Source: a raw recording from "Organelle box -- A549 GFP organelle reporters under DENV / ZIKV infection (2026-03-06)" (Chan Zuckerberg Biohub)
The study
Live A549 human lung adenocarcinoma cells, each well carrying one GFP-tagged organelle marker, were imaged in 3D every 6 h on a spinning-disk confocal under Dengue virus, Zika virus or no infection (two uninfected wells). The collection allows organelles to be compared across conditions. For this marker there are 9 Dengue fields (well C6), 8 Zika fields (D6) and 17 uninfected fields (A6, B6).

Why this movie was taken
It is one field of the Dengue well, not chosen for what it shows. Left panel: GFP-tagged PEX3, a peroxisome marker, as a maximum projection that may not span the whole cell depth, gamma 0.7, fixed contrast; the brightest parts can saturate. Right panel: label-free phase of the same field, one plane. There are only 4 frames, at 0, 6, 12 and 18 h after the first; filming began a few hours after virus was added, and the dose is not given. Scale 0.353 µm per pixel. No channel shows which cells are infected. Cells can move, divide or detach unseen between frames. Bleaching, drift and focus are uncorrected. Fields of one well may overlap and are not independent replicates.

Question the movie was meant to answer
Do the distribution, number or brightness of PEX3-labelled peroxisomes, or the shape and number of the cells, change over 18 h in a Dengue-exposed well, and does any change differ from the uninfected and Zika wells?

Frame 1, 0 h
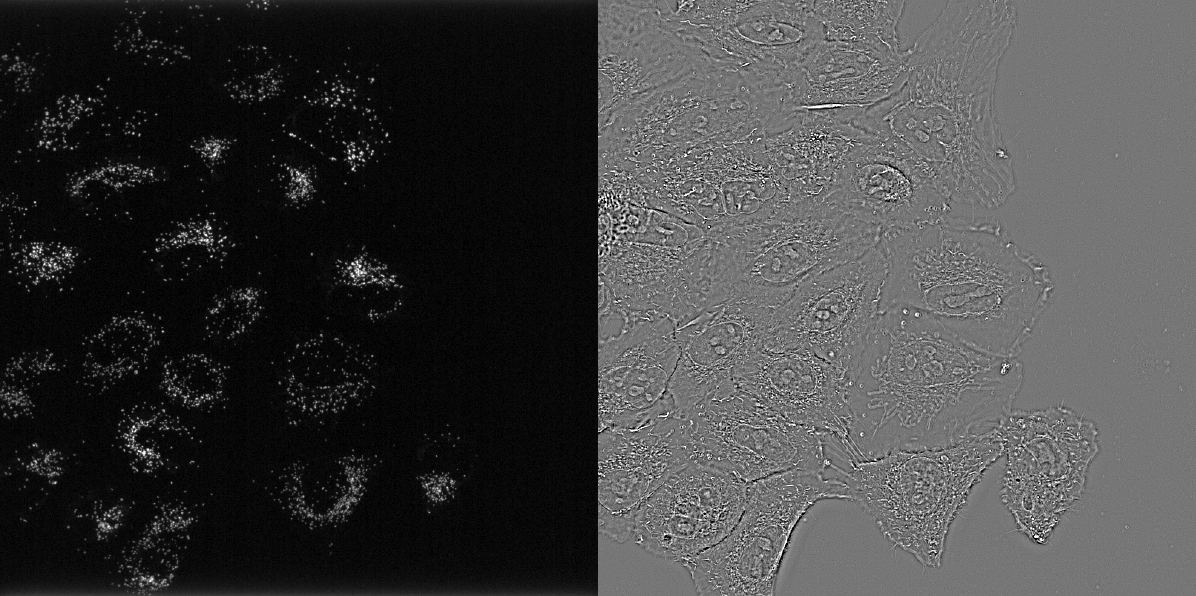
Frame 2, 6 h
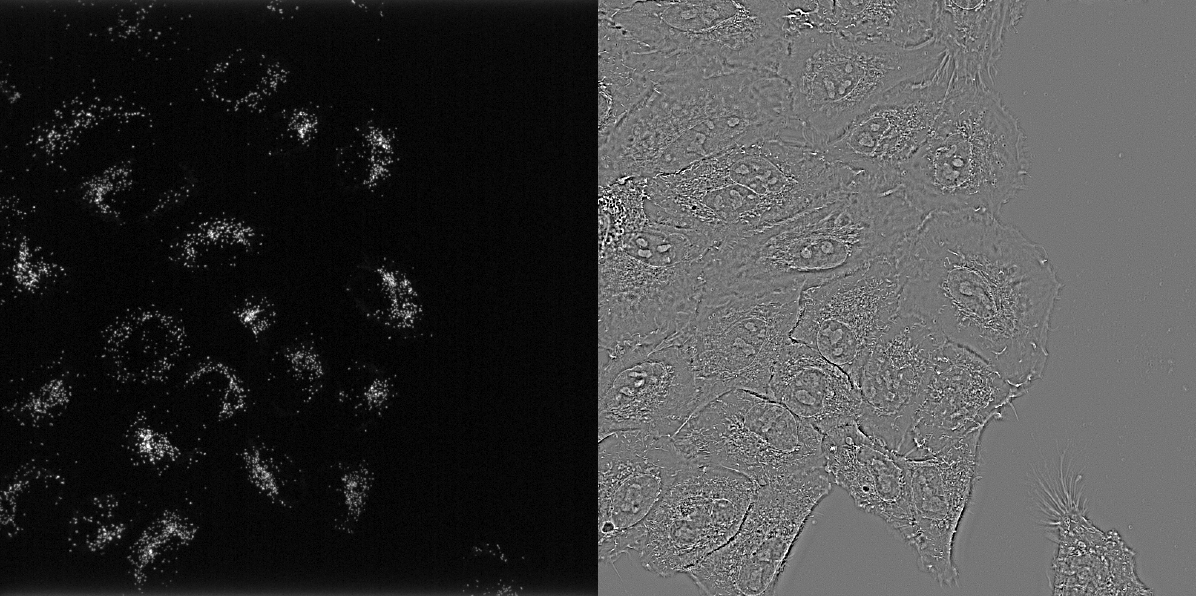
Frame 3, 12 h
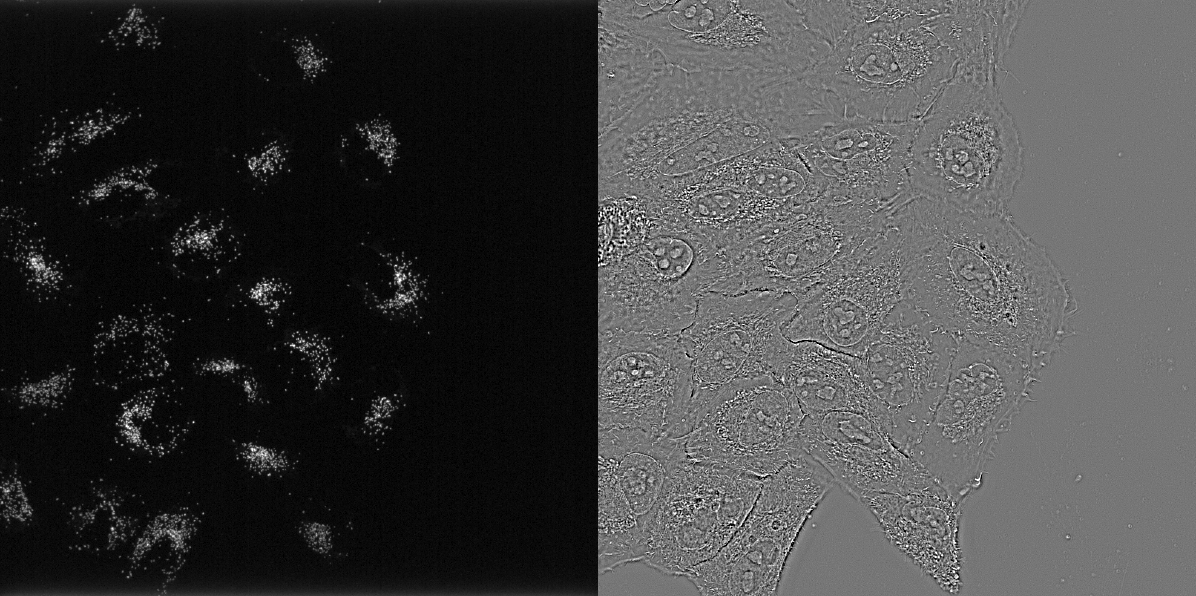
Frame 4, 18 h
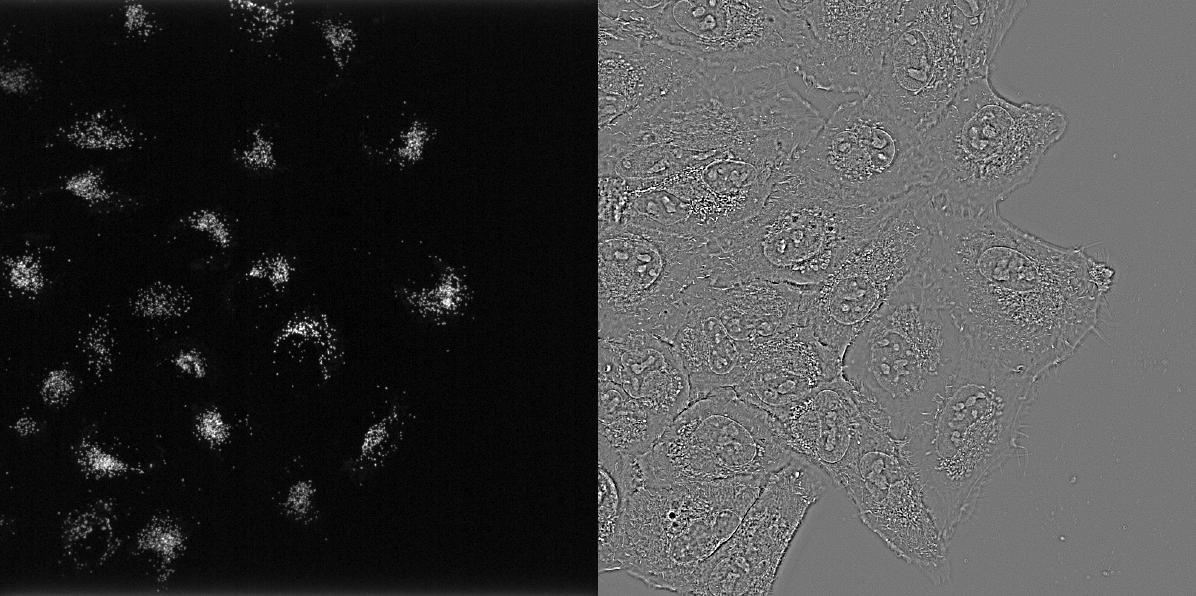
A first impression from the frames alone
PEX3-labelled peroxisomes gather steadily into compact, one-sided clusters without loss of total signal. Seen: at 0 h many cells carry wide rings or crescents of separate puncta, and by 18 h most hold one tight juxtanuclear group. The notes record typical group radius falling from 6.9 to 6.3, 5.6 and 4.8 µm, with total PEX3 signal about 10% higher, so redistribution fits better than wholesale loss. This exceeds the change in the few other fields compared. Known: dynein and kinesin position peroxisomes along microtubules. Inference: the balance of transport has shifted inward, or cells have become smaller or thicker. Infection is one possible cause, but it is unmarked and this is one field.

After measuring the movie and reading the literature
Peroxisomes bunch tighter in one Dengue-exposed well
Over 18 hours in one Dengue-exposed well, the share of lung cells whose peroxisomes formed a tight bunch rose from 12 of 51 to 37 of 70 over three fields, but not in two uninfected fields (8 of 26 to 12 of 40); whether the virus causes this is untested.

Tests that would settle a Dengue cause are missing: no infection marker, one Dengue well, no cell height, no blind scoring. What follows describes cells in that well.

In the main field, peroxisomes at 0 h often lie in rings and crescents; by 18 h most sit in a compact group beside or over the nucleus. Cells with half their signal inside 5.0 µm rise from 4 of 17 to 11 of 17 (counted). Median half-signal radius falls from 6.9 to 4.25 µm, robust to assignment radius and brightness. Coarse automatic segmentation falls steadily, 6.95, 6.15, 5.77, 4.59; fine segmentation does not. Field signal rises 7%, but puncta fall 26% and signal per cell falls, so 'without loss' holds only for the field total.

Polarity around the nucleus rises 0.51 to 0.83, while distance to the nuclear centre does not change significantly. The better description is one-sided regrouping, not inward transport.

By hand-seeded radius it repeats in both other Dengue fields: over three fields tight cells go from 12 of 51 to 37 of 70. They go from 8 of 26 to 12 of 40 in two uninfected fields and 6 of 29 to 8 of 26 in one Zika field. Automatic segmentation supports Dengue 3 but not Dengue 8. Uninfected fields filled up without compaction, so crowding alone is insufficient, though area explains Dengue 3. Adjusted 18 h/0 h ratios are 0.83 Dengue, 1.02 uninfected, 0.99 Zika, with cells, not wells, as units.

Evidence against a viral reading: Dengue fields started looser than controls (6.70 vs 5.98 µm, p=0.12). They end at a polarity that one uninfected field also reaches, and two of three end near that field's radius. A pair ratio rises in Zika as well, and a half-excess radius falls in Zika and one uninfected field as much as in the main field. Settling of this well is therefore the strongest rival. The maximum projection could contribute through thicker cells or peroxisomes leaving its depth; blur rose most in the main field.

The record reports no results. The nearest opened paper shows peroxisomes relocating near hepatitis C replication complexes; others show flavivirus-related peroxisome loss and perinuclear ER gathering in Zika and Dengue. I found no report of one-sided peroxisome bunching under Dengue in my searches of open literature. Compaction in these Dengue fields is seen; its cause and mechanism are untested, and I put a Dengue cause at about one in four (inference).

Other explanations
1. Well history: Dengue cells started flatter and looser, then settled to the usual layout. For: start 6.70 vs 5.98 µm (p=0.12); end polarity matches uninfected2_3. Against: pooled end radius 4.85 vs 5.77 µm (p=0.0036, cells as units). Not excluded; about 0.4, the strongest rival.

2. Crowding, division or smaller cells. For: radius scales with territory area; in Dengue 3 area explains the fall (1494 to 957 µm2; R50 over root area 0.173 to 0.170). Against: territory did not shrink in the main field (1136 to 1344) or Dengue 8 (1244 to 1326); uninfected coverage rises 0.61 to 0.90 and 0.63 to 0.88 without compaction. About 0.15 as the whole explanation; likely a contributor.

3. Projection, cell height or focus. The maximum projection may not span the depth: rounder cells would overlap peroxisomes in 2D, and outlying peroxisomes leaving the depth or focus range would also shrink R50. For: puncta fall 26% in the main field and spot blur rises most there. Against: flat, spread cells in phase at 18 h, field total not lower, and puncta rise in Dengue 8 and 3 (1807 to 1977; 2307 to 2844, a check, with rising cell numbers). Height unmeasured; about 0.15.

4. Bleaching or drift. Field signal does not fall; shifts are small. Below 0.05.

5. General retraction of granular organelles. Phase texture shows no inward shift (main 1.61 to 1.52, p=0.99; Dengue 3 falls 1.66 to 1.26), but the measure has no positive control, so this is uninformative.

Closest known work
Nearest opened: PMC10551450 (passages): hepatitis C virus relocates peroxisomes near its replication complexes and alters their form and number in about 30% of infected Huh-7 cells. Same: peroxisome relocation with a virus of the same family. Differs: different genus and cell; the passages read give no time course of one-sided gathering. What is left as new, if Dengue were shown to be the cause: one-sided bunching in Dengue-exposed A549 cells followed over 18 h.

PMC10754076 (passages opened): Zika, and by its supplement Dengue, concentrate ER into perinuclear main replication compartments, rising from 16 h after infection, independent of microtubules and actin. Same: perinuclear gathering on a similar timescale. Differs: ER; the word peroxisome returned no passage. It would predict the effect in Zika too, where it is weak here.

PMC8874546 (passages opened): cites fewer peroxisomes in Dengue, Zika and West Nile infection and shows it for Zika capsid in A549. Abundance, not position. The lower per-cell signal and main-field puncta count here could fit a modest loss.

PMC6678468 (passages opened): Zika cuts peroxisome number 60-70% at 48 h in fetal astrocytes. No passage on positioning was returned.

PMC6598784 (abstract only): RSV causes dynein-dependent perinuclear clustering of mitochondria.

PMC6307868 (abstract only): ACBD5 expression redistributes neuronal peroxisomes; no virus.

You 2015 (Dengue/West Nile and peroxisomes), cited in these, was not opened.

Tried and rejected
- k-nearest-puncta distance: barely changed (main k10 4.60 to 4.37, k30 9.24 to 8.83). It is insensitive because packed spots merge, but it did not support the finding.
- Fine-seeded watershed: splits ring cells and understates 0 h radius. It gives main p=0.04, Dengue 8 p=0.67, Dengue 3 p=0.0009, controls not significant. Coarse seeds: 0.0005, 0.12, 0.0006, controls not significant.
- Mask-normalised g(r): depends on cell number; only within-field ratios used.
- Pair ratio as a Dengue discriminator: rejected. Dengue 2.37 to 4.36, 2.29 to 3.06, 2.16 to 2.98; Zika 2.37 to 3.02; uninfected 2.18 to 2.29 and 2.19 to 2.46.
- Half-excess radius as a discriminator: rejected. Dengue 6.21 to 5.72, 7.39 to 5.64, 8.35 to 5.07; Zika 5.19 to 4.57; uninfected 7.87 to 7.55 and 7.17 to 6.12.
- Per-cell filtered signal falls in all 3 Dengue fields (56 to 44, 63 to 49, 67 to 49; p 0.07, 0.10, 0.04), not in controls; cannot separate loss from packing.
- Phase texture proxy: not validated.
- Phase registration in other fields: implausible large shifts; ignored.
- Hand seeds were placed with condition visible, with some nuclei uncertain and unclear cells skipped; giant and multinucleate cells were excluded from per-field tests and a check, but not from the pooled R50 and difference in a check.

